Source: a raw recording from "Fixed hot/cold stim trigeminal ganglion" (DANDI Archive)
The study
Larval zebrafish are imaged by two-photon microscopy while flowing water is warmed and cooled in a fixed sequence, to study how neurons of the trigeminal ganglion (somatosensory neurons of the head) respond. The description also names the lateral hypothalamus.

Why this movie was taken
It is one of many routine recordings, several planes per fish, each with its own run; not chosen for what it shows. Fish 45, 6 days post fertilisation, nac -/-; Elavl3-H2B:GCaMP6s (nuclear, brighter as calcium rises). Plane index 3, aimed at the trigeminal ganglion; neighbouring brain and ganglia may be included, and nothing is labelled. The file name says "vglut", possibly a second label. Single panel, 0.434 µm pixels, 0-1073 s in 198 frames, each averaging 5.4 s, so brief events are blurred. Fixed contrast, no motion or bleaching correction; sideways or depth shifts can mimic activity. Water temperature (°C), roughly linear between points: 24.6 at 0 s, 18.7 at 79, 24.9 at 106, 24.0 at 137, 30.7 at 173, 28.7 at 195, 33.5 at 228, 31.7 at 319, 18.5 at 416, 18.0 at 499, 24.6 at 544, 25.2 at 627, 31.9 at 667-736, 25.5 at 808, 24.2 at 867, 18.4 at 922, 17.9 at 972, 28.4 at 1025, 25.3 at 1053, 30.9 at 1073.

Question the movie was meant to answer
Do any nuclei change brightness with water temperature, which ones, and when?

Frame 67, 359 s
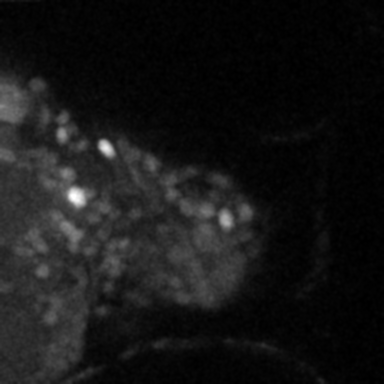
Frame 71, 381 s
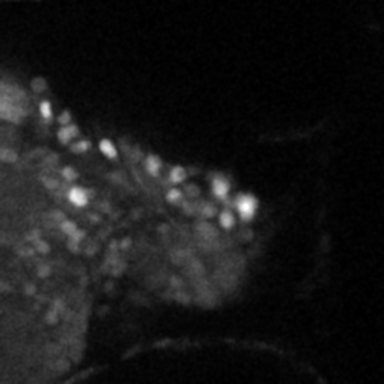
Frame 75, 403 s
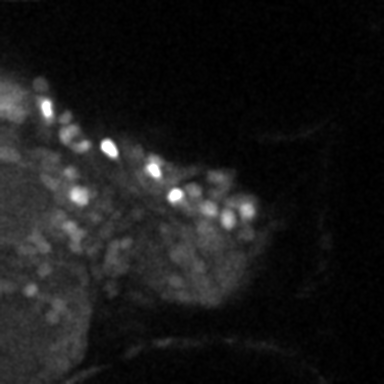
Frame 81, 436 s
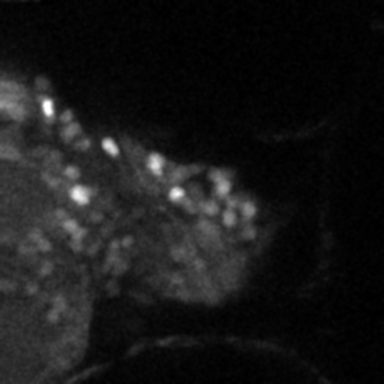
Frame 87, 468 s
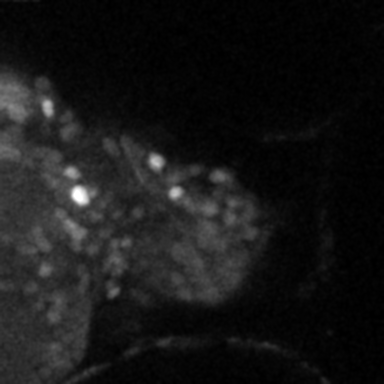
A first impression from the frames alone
A nucleus with history-dependent activity: on near 25 °C after heat, off near 25 °C after cold. This nucleus flashes at 267-272 s, returns by 316 s before cooling starts, stays bright through cooling, and fades in the cold hold. It returns by 730 s in steady heat and is still bright at 855 s near 24-25 °C and through the next cold ramp, roughly 200 s in all. On the 25 °C plateau that follows cold (550-643 s) it is not visible. The same temperature thus gives two states depending on the preceding one. A cell in this place was also bright in the first cold (71-87 s), so it is neither simply warm nor simply cold. A long-lasting after-effect of heat, extended by cold drive, is one possible reading.

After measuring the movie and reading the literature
Cold-responsive nucleus also lights up in heat
One spot that looks like a single sensory neuron in a baby fish's head brightened in the cold, but also tens of seconds into warm 32 °C water, and at about 25 °C it was bright after heat and dark after cold; bright-after-heat is shared by other cold-responsive cells and is mostly explained by their reacting to recent cooling.

What could not be shown comes first. There is no depth stack or motor record, so whether the spot is one cell, and whether its heat firing follows movement, is untested. A population test of firing in constant heat came out negative: 4 of 42 cold-responsive nuclei, the target included, fired in the second 32 °C hold against 2 of 42 on the 25 °C plateau after cold (p=0.63).

The nucleus itself behaves as described. It lights up in the first cold, is dark at 25 and 30 °C, flashes in heat at 266-272 s, comes on at 310-315 s, stays on through cooling, peaks in the cold and fades. In the second cycle it comes on from 718 s, 18 s before cooling begins, with the logged water constant at 31.9 °C. Near 25 °C it reads 0.326 after heat and 0.069 after cold. Saturation and repeated frames are excluded. Averaging to 5.4 s and slow indicator decay may blur onsets but would not make signals this long; a single plane could merge two cells.

The 25 °C contrast is largely ordinary. Comparing present with recent temperature, plus a cold term, predicts the other cycle with R2 0.67-0.77; fixed tuning gives about 0.05. The two holds also differ in slope, one slowly cooling and one slowly warming. The contrast is shared: 13 of 42 cold nuclei are active at 25 °C after heat and 2 of 42 after cold, in all six movies taken together (discordant 12 vs 1), including cells with no heat firing, such as main (46,108), 0.73 vs 0.01. Nuclei are not fully independent, since planes share three fish.

What remains is the target's heat firing, which this model underpredicts 2.5- to 4.6-fold. A heat-plus-cold model gets those levels nearly right in the held-out cycle, but does less well overall (R2 0.67, 0.47), and combining all three terms does worse than cooling plus cold (0.44, 0.53). In the first heat hold 10 of 42 cold nuclei fired, but the water was slowly cooling from its overshoot, and five of those are in one movie that shows none in the second hold.

The spot's shape differs slightly between heat and cold. Distant tissue predicts that (r about 0.85), which favours one nucleus at shifting depth, yet two overlapping nuclei remain possible. Tissue state is also not matched between the two 25 °C holds.

Mammalian cold receptors with a paradoxical heat response are known (PMC10454529). At most this adds one possible fish example. No source paper was found.

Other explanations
1. Two overlapping nuclei, one warm and one cold: about 0.3, not excluded. For: slimmer shape in heat and early cooling than in cold and post-heat 25 °C (template correlation about 0.96 across, 0.99 within; centroid shift 1-2 px); two-component residual 0.095 vs 0.153 for one. Against: the mixing fraction is predicted across cycles by distant tissue (r 0.83, 0.86) and both components rise at the second heat onset. Depth and temperature are confounded.
2. Pure relative cooling, no heat drive: about 0.25. For: best held-out fit; cycle 1 heat includes a slow fall from 33.5 to 31.7 °C; the logged temperature is a summary. Against: the level in late heat is underpredicted, and cycle 2 onset is at logged constant 31.9 °C.
3. Movement-linked or spontaneous firing in heat: about 0.2. The neighbouring group flashes at 261, 288, 697, 713-718 and 740 s, near but not locked to the onsets; another nucleus fires alone at 595 s at 25 °C; population test (a) does not beat the plateau rate.
4. Tissue depth or shift alone: about 0.07. Against: large local changes within one or two frames. But tissue correlation across the 261-266 s step is 0.941 and across 718-729 s 0.942, below the adjacent-frame median 0.978, partly because the neighbouring group was flashing; tissue components fit the trace in-sample at R2 0.81 (5 components); post-heat and post-cold 25 °C frames match only at 0.87-0.92. So tissue state is not matched across the contrast.
5. A lasting heat latch at 25 °C, as first proposed: about 0.12; not required, but heat plus cold does transfer at R2 0.67 and 0.47, so not refuted.

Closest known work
Nearest opened: PMC10454529, mouse corneal cold thermoreceptors. Same: cold afferents with a second, 'paradoxical' response to heat (firing again at 41-43 °C). Differs: mouse, a heating ramp. Left as new: at most one zebrafish nucleus doing something similar in a 32 °C hold in 2 of 2 cycles, single-cell identity unproved.
PMC11105118 (opened), review: zebrafish innocuous thermal sensory neurons are non-adapting over at least tens of seconds, citing a 2018 Neuron paper; fish cold sensor unknown. Same: larval zebrafish thermal neurons. Differs: no history-dependent cold nuclei in the passages read.
PMC7272120 (opened): mouse C-fibres responding to heat and cold, and cool-driven fibres suppressed by warming. Same: bimodal afferents. Differs: short stimuli.
PMC7468449 (opened): cites a 2014 paper on a dynamic set point for thermal adaptation via TRPM8, not read; a lead only.
PMC5985529 and PMC6763370: tried, not in the open collection.

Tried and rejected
- Earlier claim that heat-hold firing recurs as a class: narrowed. Stricter count: first hold 10 of 42 vs plateau 2 of 42 (discordant 9 vs 1, p=0.021), but that hold contains slow cooling and 5 of the 10 are in one movie (f48 z0), where 0 of 9 fire in the second hold. Second hold 4 of 42 (p=0.63). Both cycles: 3 of 42, the target and two f53 z3 sites, one of which is also active on the post-cold plateau.
- f48 z0 (128,100), cited earlier for cycle 2, also flares on the 25 °C plateau and at other times, and did not survive the stricter count.
- f48 z4: 0 of 5 in either heat hold.
- Counts in checks (127 sites) and 36 (59 sites) included warm cells and tissue drift; replaced.
- Slow heat term added to cooling: fits in-sample elsewhere but transfers worse.
- Adaptation times of 150 s or more fit worse.
- Pixel search for the whole pattern: recovers the target, elsewhere mostly slow warm cells.
- Tissue matching of the two 25 °C states: no close matches.
- PMC6764460 was a wrong paper.

